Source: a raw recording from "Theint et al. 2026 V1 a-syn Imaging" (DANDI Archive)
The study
Lewy body dementias involve alpha-synuclein aggregates in cortical neurons and impaired visual perception. The authors inject primary visual cortex (V1) of Thy1-jRGECO1a mice with alpha-synuclein pre-formed fibrils, which seed aggregates, or a control solution, and image awake mice through a cranial window over the following months.

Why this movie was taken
It is one of many recordings of spontaneous or visually evoked activity, not chosen for what it shows. Mouse 598, head-fixed, 4 months after injection; fibrils or control is not stated. Two-photon imaging of upper-layer V1; jRGECO1a brightens when neurons and their processes fire and does not report aggregates. Left: fluorescence. Right: the same field as rise above each pixel's 30th percentile, 0% black to +75% white; faint flickering grain is photon noise. Gratings in one of 8 directions lasted 1 s with 3 s gray between; onset times and directions are not in the file. The excerpt runs 0 to 59.6 s, 150 frames about 0.4 s apart, each averaging 4 raw frames, so fast events blur. Pixels 1.1 µm. Frames were rigidly aligned (shifts up to 13 raw px), but motion in depth and bleaching remain.

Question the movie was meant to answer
Which cells change in brightness during grating viewing, when, and how strongly?

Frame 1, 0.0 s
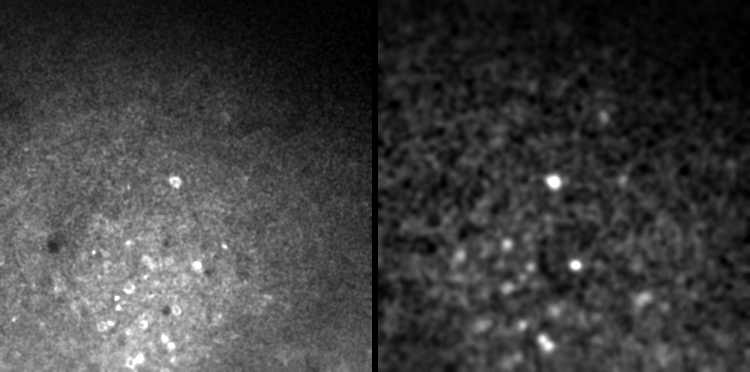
This is upper-layer primary visual cortex in an awake mouse, where excitatory neurons sit within a dense felt of dendrites and axons. Thy1 drives jRGECO1a mainly in pyramidal cells. When a cell spikes, calcium enters through voltage-gated channels, binds the indicator and brightens it. The signal outlasts the spikes by a few hundred milliseconds: in Thy1-jRGECO1a mice, V1 responses fall by half in about 0.11 to 0.18 s after their last peak (PMC6181368). In healthy mouse V1, many neurons prefer particular grating directions, and running and arousal also change their firing. The experiment asks which cells respond to the gratings, and how strongly, in cortex that may carry seeded alpha-synuclein aggregates, which the indicator does not report.

Several cell bodies appear as rings because the indicator is largely kept out of the nucleus. The smaller bright dots are probably dendrites cut across or indicator trapped in lysosomes, which is known in these mice (PMC6181368). The dark round gaps are probably vessels.

The tissue is already active at the start. One relatively isolated ring-shaped neuron and a compact cell below it are at or near the top of the +75% scale, and a close pair near the lower edge is also raised. About ten other spots are modestly elevated, and the neuropil between them is raised too, by roughly 14% over its typical level, so activity is shared as well as cellular. These cells probably fired just before or during this frame, but whether a grating or spontaneous activity drove them cannot be told from it.

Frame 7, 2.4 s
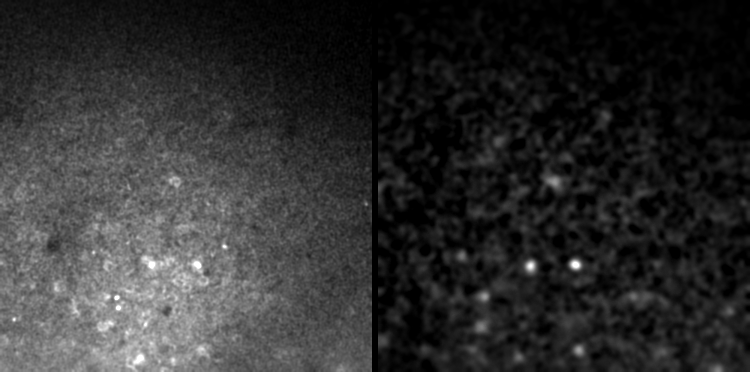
The isolated ring-shaped neuron's calcium signal decays: it stays near the top of the scale through 0.4 s, is down to about half by 0.8 s, reaches roughly a quarter by 1.6 s and begins to recover at 2.4 s. Firing that tails off while calcium is pumped out and unbinds the indicator would do this. The close pair near the lower edge and several nearby rings fade over the same second, and the neuropil falls in parallel from about 14% to 5% above its typical level by 1.6 s. The tissue outlines barely change meanwhile, so a shared episode of activity dying away explains the fall better than movement does.

The compact cell below stays near maximum throughout, and its neighbour gains signal unevenly until it is strongly raised. Because this indicator decays within a fraction of a second, such steady brightness needs continued firing or a body that simply sits in focus; the movie cannot yet separate these. One ring-shaped cell higher in the field brightens only at 1.2 s, consistent with a short burst.

No synchronous response marks a grating onset.

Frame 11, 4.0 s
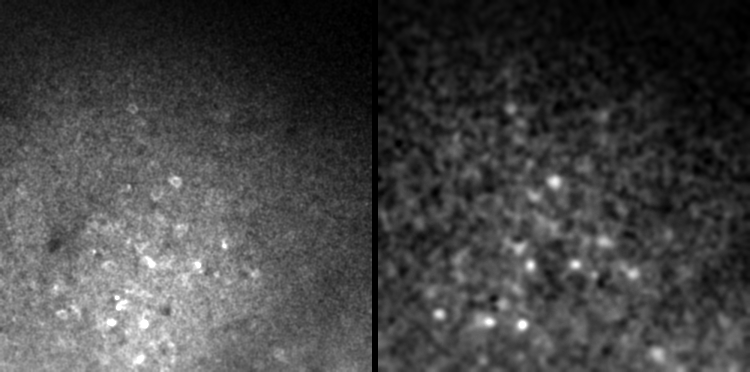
The isolated ring-shaped neuron fires what looks like a second brief burst: its calcium signal doubles to the top of the scale at 2.8 s, drops at 3.2 s and is mostly gone by 3.6 s. The two persistent cells and the small bright dots below hold steady meanwhile, so a focus shift is unlikely to explain it. It brightens again, less strongly, at 4.0 s.

At 4.0 s activity becomes more widespread: the neuropil jumps from about 8% to 18% above its typical level, and several cells, including a low cluster, rise together. Just before this, from 3.2 s and most strongly at 3.6 s, a faint even glow appears over the whole field, even in the upper corner where there is almost no labelled tissue. Calcium in neurons cannot produce that, so stray light from the stimulus screen is a likely source, and a grating may have just begun. A change in arousal remains possible.

Tissue also moved at 4.0 s: some landmark dots weaken or change shape and dark patches appear beside others. Some newly bright cells may therefore simply have entered focus. One cell in the low cluster had already been climbing since 2.8 s, which favours real calcium build-up there.

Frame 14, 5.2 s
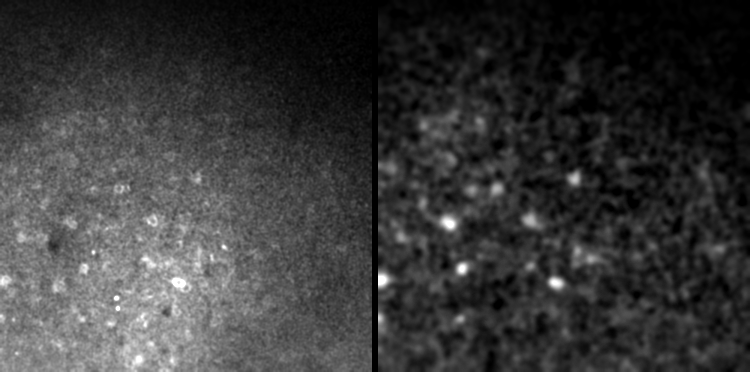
The shared network event suspected at 4.0 s peaks and then subsides. The neuropil reaches about 24% above its typical level at 4.4 s, some 0.8 s after the brief glow, persists mainly on the left at 4.8 s and is still about 11% up at 5.2 s. A shared volley of input and local firing would raise calcium across many processes like this. Its timing suits a response to a grating, although arousal or movement could add to it.

The set of bright cells also turns over almost completely. The isolated ring-shaped neuron stays high through 4.4 s and is nearly at rest by 4.8 s, and the long-persistent compact cell fades steadily. A cell beside the small vessel-like gap is saturated at 4.4 s, still bright at 4.8 s and lost at 5.2 s, while the earlier low cluster largely disappears. The imaged plane stays displaced from 4.0 to 5.2 s, so movement in depth probably explains much of this turnover.

Changes between 4.8 and 5.2 s are more trustworthy, since the displacement is steady and the paired landmark dots stay sharp. One upper neuron drops from near maximum to weak while its ring remains visible, as after a burst. A cell to its lower left and a ring-shaped cell lower down stay high, consistent with continued firing.

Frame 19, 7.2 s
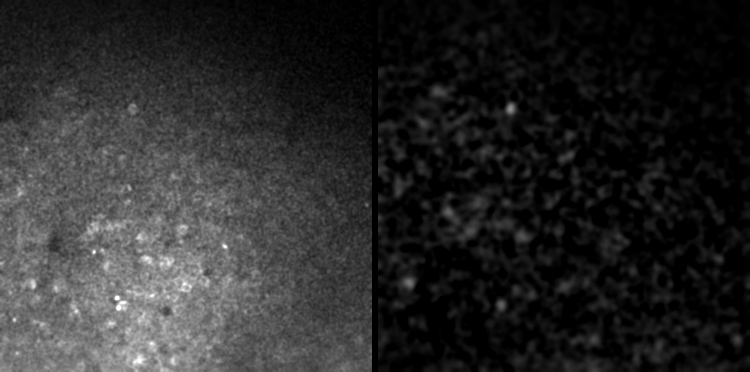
The network settles from the earlier volley into a quiet state, with brief firing by individual cells on the way down. The cells left bright at 5.2 s fade by 5.6 s, most of them markedly. The neuropil is down to about 4% above its typical level by then, jumps briefly to about 10% at 6.0 s, eases through 6.4 and 6.8 s and is near its typical level at 7.2 s. No glow accompanies the 6.0 s rise, so it is probably spontaneous or arousal-related rather than grating-driven.

At 6.0 s, two neighbouring cells above the small vessel-like gap jump to high signal and drop sharply by 6.4 s. Their outlines stay visible to 7.2 s, so calcium clearing after a burst explains the fall better than lost focus. Their onset is less certain because a nearby ring vanishes as they appear. A cell near the large vessel-like gap peaks at 6.4 s, weakens at 6.8 s and is gone by 7.2 s, probably another burst.

The upper ring-shaped neuron stays raised from 6.0 s onward, through repeated firing or simply by entering focus. This staggered activity, between gratings if the glow marks them, looks mainly spontaneous.

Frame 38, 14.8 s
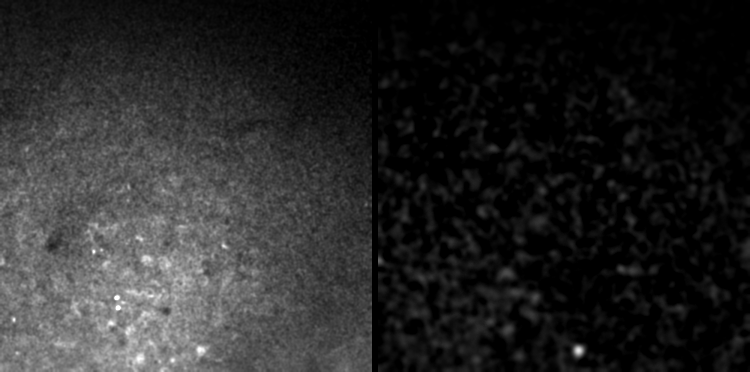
Activity now shows a repeating pattern: brief network rises on a 4 s beat, with individual cells firing between them. The faint even glow returns at 7.6 and 11.6 s, exactly 4 s apart and 4 s after the first. That is the grating cycle, so it is probably screen light leaking into the detector and marking the gratings. The neuropil peaks just after each one, at 8.0 s (about 9% above its typical level) and more weakly at 12.0 s.

At 8.0 s the upper ring-shaped neuron, the isolated ring neuron and a cell low in the field are strongly raised. By 8.8 s the whole neuropil has fallen about 8% below its typical level while the landmark dots keep their brightness, so less shared activity is likelier than less light.

Just above the small vessel-like gap, one cell is raised at 9.6, 11.2 and 12.4 s and then falls as its neighbour climbs from 12.4 s to a peak at 13.6 s. The dots stay sharp, so staggered firing is plausible. The isolated neuron fires again from 13.6 to 14.4 s, 2 s off the beat, with only a small neuropil rise. A bright cell near the lower edge appears at 14.4 s and remains at 14.8 s, as after a burst.

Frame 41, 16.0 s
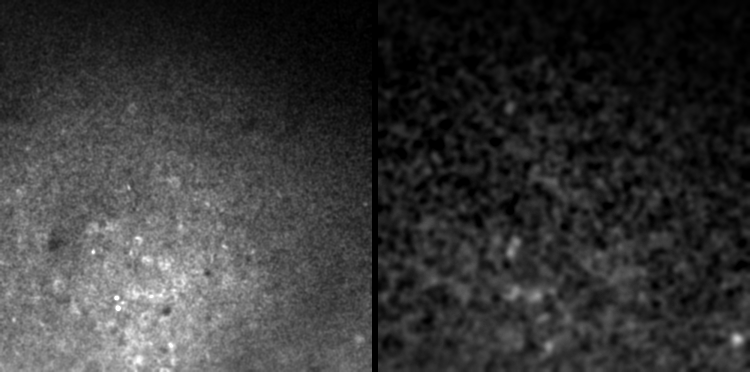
The network goes from its lull into another shared rise. The neuropil stays low through 15.2 s, lifts slightly at 15.6 s and brightens at 16.0 s to about 10% above its typical level, most clearly in the lower half of the field, probably because many axons and dendrites become active together. The rise follows the 15.6 s glow by about 0.4 s and comes 4 s after the 12.0 s rise, so a grating response is the best explanation. The smaller fluctuation at 13.6 s fell off this beat.

Individual cells join unevenly, which fits cells preferring different directions. Of the pair above the small vessel-like gap, one is raised from 15.2 s, before the glow, and its neighbour joins at 16.0 s, while the nearby landmark dots stay sharp, favouring calcium entry. A cell near the right edge climbs over the last two frames, and another high in the field appears only at 16.0 s.

The lone bright cell near the lower edge loses about three quarters of its signal by 15.2 s. Thy1-jRGECO1a responses halve within 0.2 s in V1 (PMC6181368), so the end of a burst is enough to explain this.

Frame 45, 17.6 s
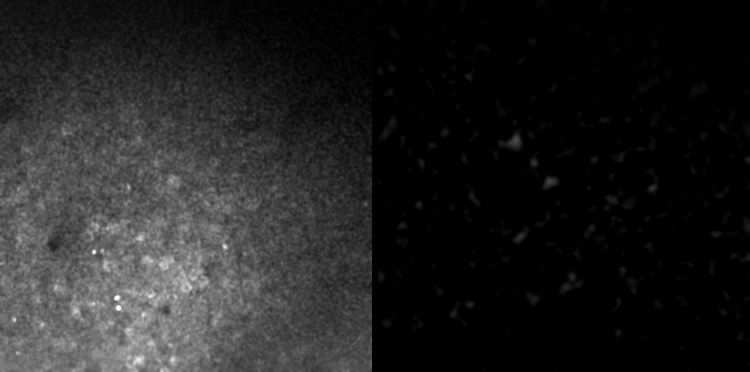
The shared neuropil rise persists at 16.4 s and subsides by 16.8 s, giving way to scattered firing. The pair above the small vessel-like gap fades from 16.4 s, and the landmark dots keep their spacing, so calcium clearance is a sufficient cause. The right-edge cell stays bright through 16.4 s and then fades.

At 16.8 s, a ring-shaped cell to the upper right of the small gap becomes strongly raised and holds at 17.2 s with the landmark dots sharp, consistent with a burst. The isolated ring neuron is moderately raised over the same two frames. Of the pair, the cell nearer the gap brightens again at 17.2 s, probably through renewed firing.

At 17.6 s nearly the whole field falls about 7% below its typical level, after the right side had begun dimming at 17.2 s. The landmark dots do not dim with it and the tissue keeps its outlines, so neither lost light nor a large movement in depth explains the fall. The neuropil probably dropped because ongoing firing of many axons and dendrites paused together. The ring cell loses most of its signal at the same time while its outline remains faintly visible, as expected if its burst ended.

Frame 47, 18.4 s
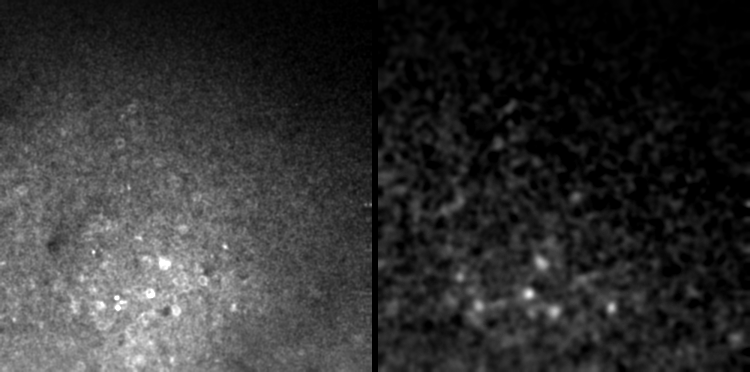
The network enters another shared rise, with strong signal in a handful of cells. The neuropil recovers first in the lower field at 18.0 s and is about 8% above its typical level by 18.4 s. No glow precedes it, and it falls about 2.5 s after the last one, so this rise is probably spontaneous or tied to arousal or movement rather than to a grating. The quick recovery from the 17.6 s low rules out bleaching as its cause.

One cell just above the small vessel-like gap jumps at 18.0 s and is still stronger at 18.4 s, consistent with continued firing. By 18.4 s a cell above it has strengthened, and others, including one beside the gap, have become bright. However, new ring outlines sharpen together while the landmark dots smear and change pattern, so tissue has shifted in depth and some of these cells may simply have entered focus.

The upper ring-shaped neuron is more convincing: its signal peaks at 18.0 s and falls by 18.4 s while its outline remains visible, suggesting a brief burst. Movement or arousal could explain both the volley and the shift.

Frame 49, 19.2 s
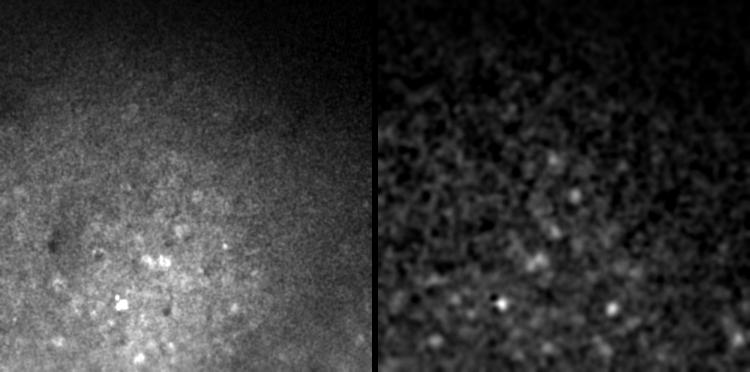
The shared rise continues in the neuropil while the set of bright cells changes again. One neuron in mid-field, above the main bright cluster and distinct from the isolated ring neuron, probably fires a strong burst: its faint ring of 18.4 s saturates the scale at 18.8 s, then falls to about a third by 19.2 s with the cell body still visible. A fall of that speed fits calcium clearance reported by this indicator, though its onset coincides with tissue movement.

The cells beside and just above the small vessel-like gap fade abruptly by 18.8 s, and their crisp rings are lost by 19.2 s. This supports the earlier suspicion that several of them had only entered focus. The strong spot at 19.2 s among the landmark dots has a dark patch beside it, so it marks displaced tissue rather than a firing cell. The cell to the right of the gap dims and returns, which could be renewed firing or motion. The neuropil holds at about 10% above its typical level and extends farther up the field. No glow has appeared, so a grating is not its likely cause; arousal with movement is.

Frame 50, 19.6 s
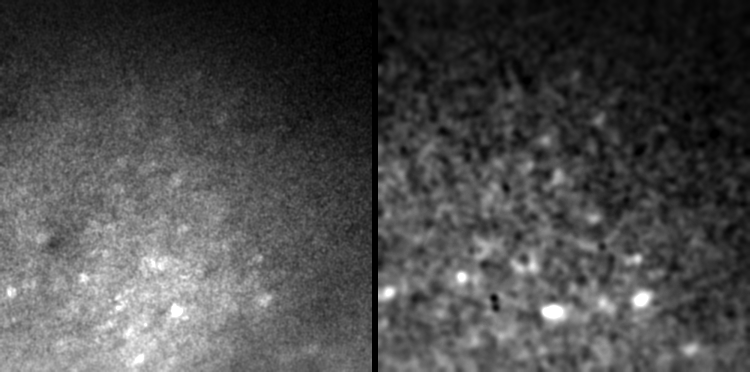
The imaged plane shifts in depth here, so a different slice of cortex is sampled while the network is in its shared rise. The paired landmark dots vanish and leave two dark spots where they sat, and a saturated cell body appears on the edge of the small vessel-like gap, which can no longer be made out. The bright spot near the lower edge stays roughly in place, which argues against a simple sideways slide.

Three other compact cells, two toward the left and one to the right of the gap, also brighten sharply from little signal. They may be active neurons, but their abrupt joint appearance is explained at least as well by entering focus. The loss of the bright mid-field cell is equally ambiguous.

The neuropil brightens across most of the field, from about 10% to 23% above its typical level. The even glow that probably marks a grating returns in this same frame, on its 4 s beat, so a visual response may now add to the rise already under way. The new plane and movement-related arousal could also contribute; the glow itself accounts for only a small part.

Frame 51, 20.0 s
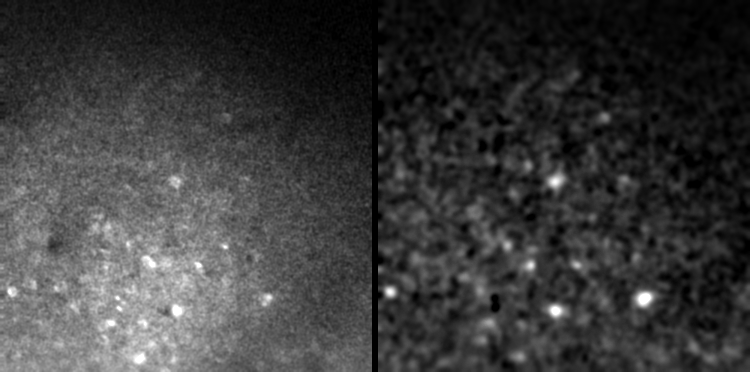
The tissue moves partway back toward its earlier depth as the shared neuropil rise fades. Cell outlines sharpen, the small vessel-like gap reappears, and the paired landmark dots are faintly visible again. These dots remain below baseline, so the original plane has not fully returned. The neuropil dims by about half across most of the field within one frame. Calcium clearance alone could be that quick with this indicator, but the returning plane may contribute.

The cell on the gap's edge, the cell to its right and the one at the far left stay strongly raised through this refocusing. Real calcium elevation is somewhat more plausible for them, although a cell that belongs to the displaced plane would also persist until that plane is left. The fourth compact cell, the second on the left, loses both signal and outline, so it probably left focus. The isolated ring neuron climbs from faint to strong, 0.4 s after the glow and much as it did at 4.0 and 8.0 s, which is consistent with a response to the grating. It also becomes sharper, so its onset is uncertain.

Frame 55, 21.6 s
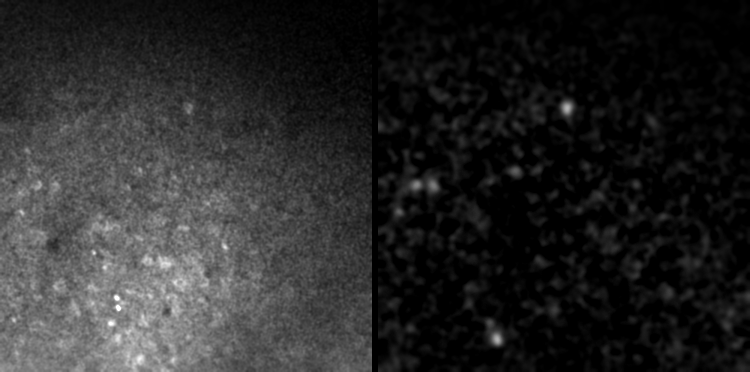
The tissue returns to its usual depth as the network settles into a quieter state. The small vessel-like gap clears and the paired landmark dots, still smeared at 20.8 s, are sharp from 21.2 s. The isolated ring neuron, the far-left cell and the cell right of the gap fade over this period, the far-left one stepwise from 20.0 to 21.6 s as decaying calcium would. Outlines also go, so focus contributes for some. The cell on the gap's edge holds through 20.8 s, then largely vanishes as the dots sharpen, so it probably belonged mainly to the displaced plane.

The neuropil is still about 6% above its typical level at 20.8 s, lifts slightly at 21.2 s and reaches that level only at 21.6 s. One upper neuron nevertheless brightens from 21.2 to 21.6 s with the dots sharp, consistent with its own burst. A cell below the dots stays raised. At the left, one cell dims while its neighbour rises, perhaps staggered firing. None of this late firing falls at a glow, so it is probably spontaneous.

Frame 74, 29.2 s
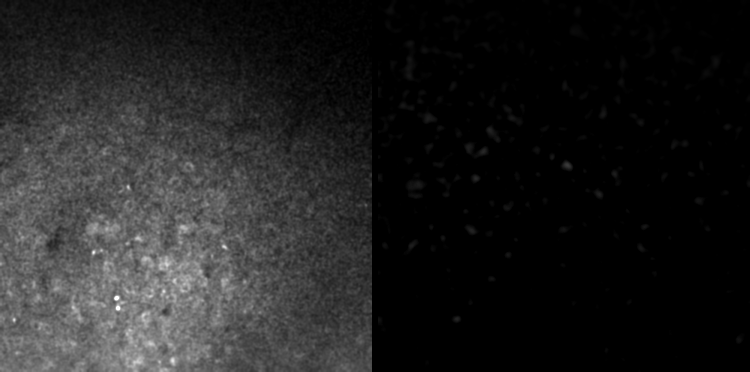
The network stays quiet, but a few cells begin to fire on the grating beat. The upper neuron and the left-hand pair lose their signal by 22.8 s, consistent with calcium clearance. The glow returns at 23.6 and 27.6 s. One of two neighbouring cells beside the large vessel-like gap brightens with it, peaking at 24.0 and again at 27.6 s; the other rises clearly the first time and weakly the second. A neuron at the far left edge rises at the same two moments and decays over about a second each time. The paired landmark dots stay sharp, so repeated firing is likely, and the timing fits visual driving by successive gratings. The neuropil barely responds, with only a slight lift from 27.6 to 28.4 s.

By 29.2 s nearly the whole field falls about 9% below its typical level, as at 17.6 s. The paired dots keep their full brightness and the tissue outlines are unchanged, so reduced light and a large depth shift are both unlikely. Tonic activity across many axons and dendrites probably dipped together, although the movie cannot show why.

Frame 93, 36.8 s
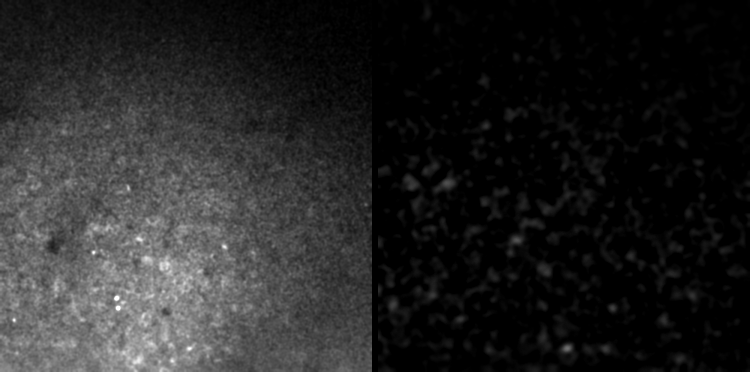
The network passes through two shared rises separated by quiet, after the 29.2 s dip recovers by 29.6 s, too quickly for bleaching. The neuropil rises modestly, by about 3 to 6%, at 31.6 and 35.6 s. Each rise arrives with the glow that probably marks a grating, so synaptic drive from the visual stimulus is the likeliest cause. At 31.6 s several cells join: one of the pair beside the large vessel-like gap, the neuron at the far left edge and a row near the lower edge. At 35.6 s fewer cells stand out, but the left-edge neuron rises again, peaking at 36.0 s, and part of the lower row returns then. A small spot to the right of the large gap is bright both times.

The left-edge neuron has now risen with every glow since 19.6 s. Unless the same direction was repeated, this suggests broad tuning.

Other firing falls between the beats or trails them. The upper ring-shaped neuron is strong at 32.0 and 32.4 s, and beside the large gap another cell climbs from 33.2 s to a peak at 34.0 s, probably a separate burst. A third dot appears below the sharp landmark dots at 32.8 s as the lower row fades, so slight depth movement may contribute there.

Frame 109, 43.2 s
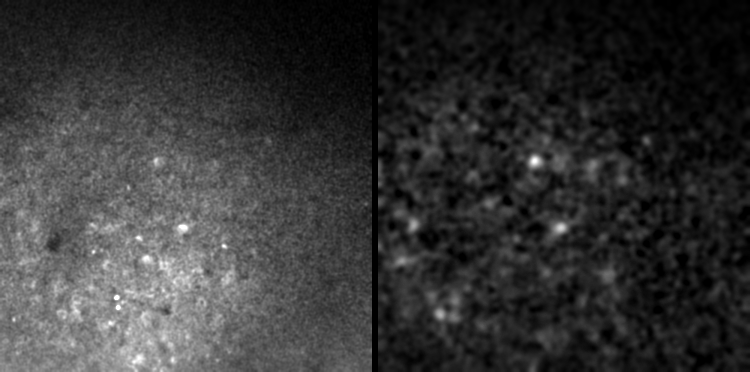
The network passes through a weak and then a stronger shared rise, recruiting largely different cells. After a low at 38.8 s, the neuropil lifts slightly with the glow, peaking at 40.0 s, while the left-edge neuron and part of the lower-edge row brighten, much as at 31.6 s. The left-edge neuron is near its strongest. The landmark dots stay sharp, so renewed firing in response to the grating is likely. Activity between beats follows: two cells higher in the field are raised at 40.8 s, and a ring-shaped cell to the upper right of the small gap only at 41.2 s, probably separate bursts. By 42.0 s this has subsided.

At 43.2 s the neuropil brightens more broadly, to about 7% above its typical level, as the next glow is only beginning. A mid-field cell with a faint outline at 42.0 s becomes strongly raised, consistent with calcium entry. An upper neuron and cells left of the landmark dots also brighten, but the small gap blurs and rings sharpen there, so some may have entered focus.

Rises have now come on a 4 s beat since the first seconds. Different preferred directions could explain the changing cells, but the directions are unknown, and spontaneous activity or motion also contributes.

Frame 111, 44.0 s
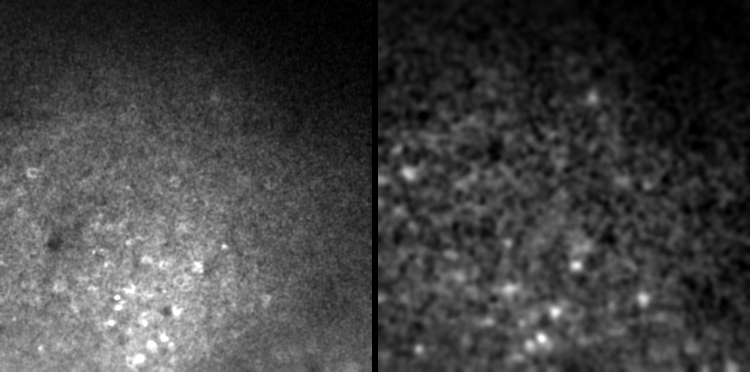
The shared rise strengthens as the grating-linked glow reaches its peak at 43.6 s: the neuropil climbs from about 7% to 11% and then 17% above its typical level at 44.0 s, probably because many axons and dendrites are active together. The active cells change almost completely, however. The mid-field cell drops from strong to about half within 0.4 s and to weak by 44.0 s. Its outline remains visible and the speed suits this indicator, so calcium is probably clearing. The upper neuron loses signal and outline together, so lost focus may contribute there.

Two neighbouring cells in the lower-edge row become strong at 43.6 s and remain raised at 44.0 s, consistent with continued firing. By 44.0 s, a cell bordering the small vessel-like gap, others above and to its right, and a left-edge ring cell have joined. Because the landmark dots change shape at 44.0 s, some may have entered focus. The left-edge neuron that had followed the previous six glows does not rise this time, either because this direction failed to drive it or because it left the plane. A grating response fits the timing of the shared rise, and movement or arousal, which began slightly earlier, could add to it.

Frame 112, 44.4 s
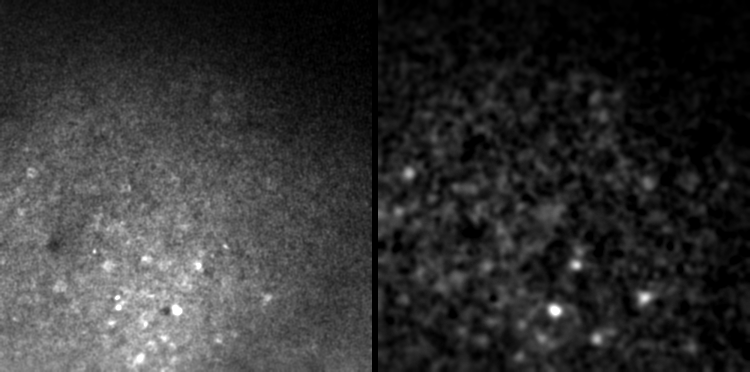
The shared network rise subsides while a few neurons stay strongly active. The neuropil dims across nearly the whole field within 0.4 s, from about 17% to 7% above its typical level. Calcium clearance from many axons and dendrites can be this fast, since Thy1-jRGECO1a responses in V1 halve within 0.2 s (PMC6181368). Some change of focus remains possible.

The cell bordering the small vessel-like gap instead climbs from strong to saturated, while the cells above and to the right of the gap hold near their earlier levels. Continued firing could explain this, and the landmark dots are reasonably distinct here. However, the cell at this gap's edge appeared with a depth shift at 19.6 s, so focus could still contribute.

The two lower-edge cells drop from strong to weak as their bodies fade, and a cell beside the landmark dots disappears, so clearance and lost focus are mixed. A cell to the lower right of the gap becomes moderately raised, through firing or entering focus. The left-edge ring cell weakens but keeps its outline, which favours clearance there.

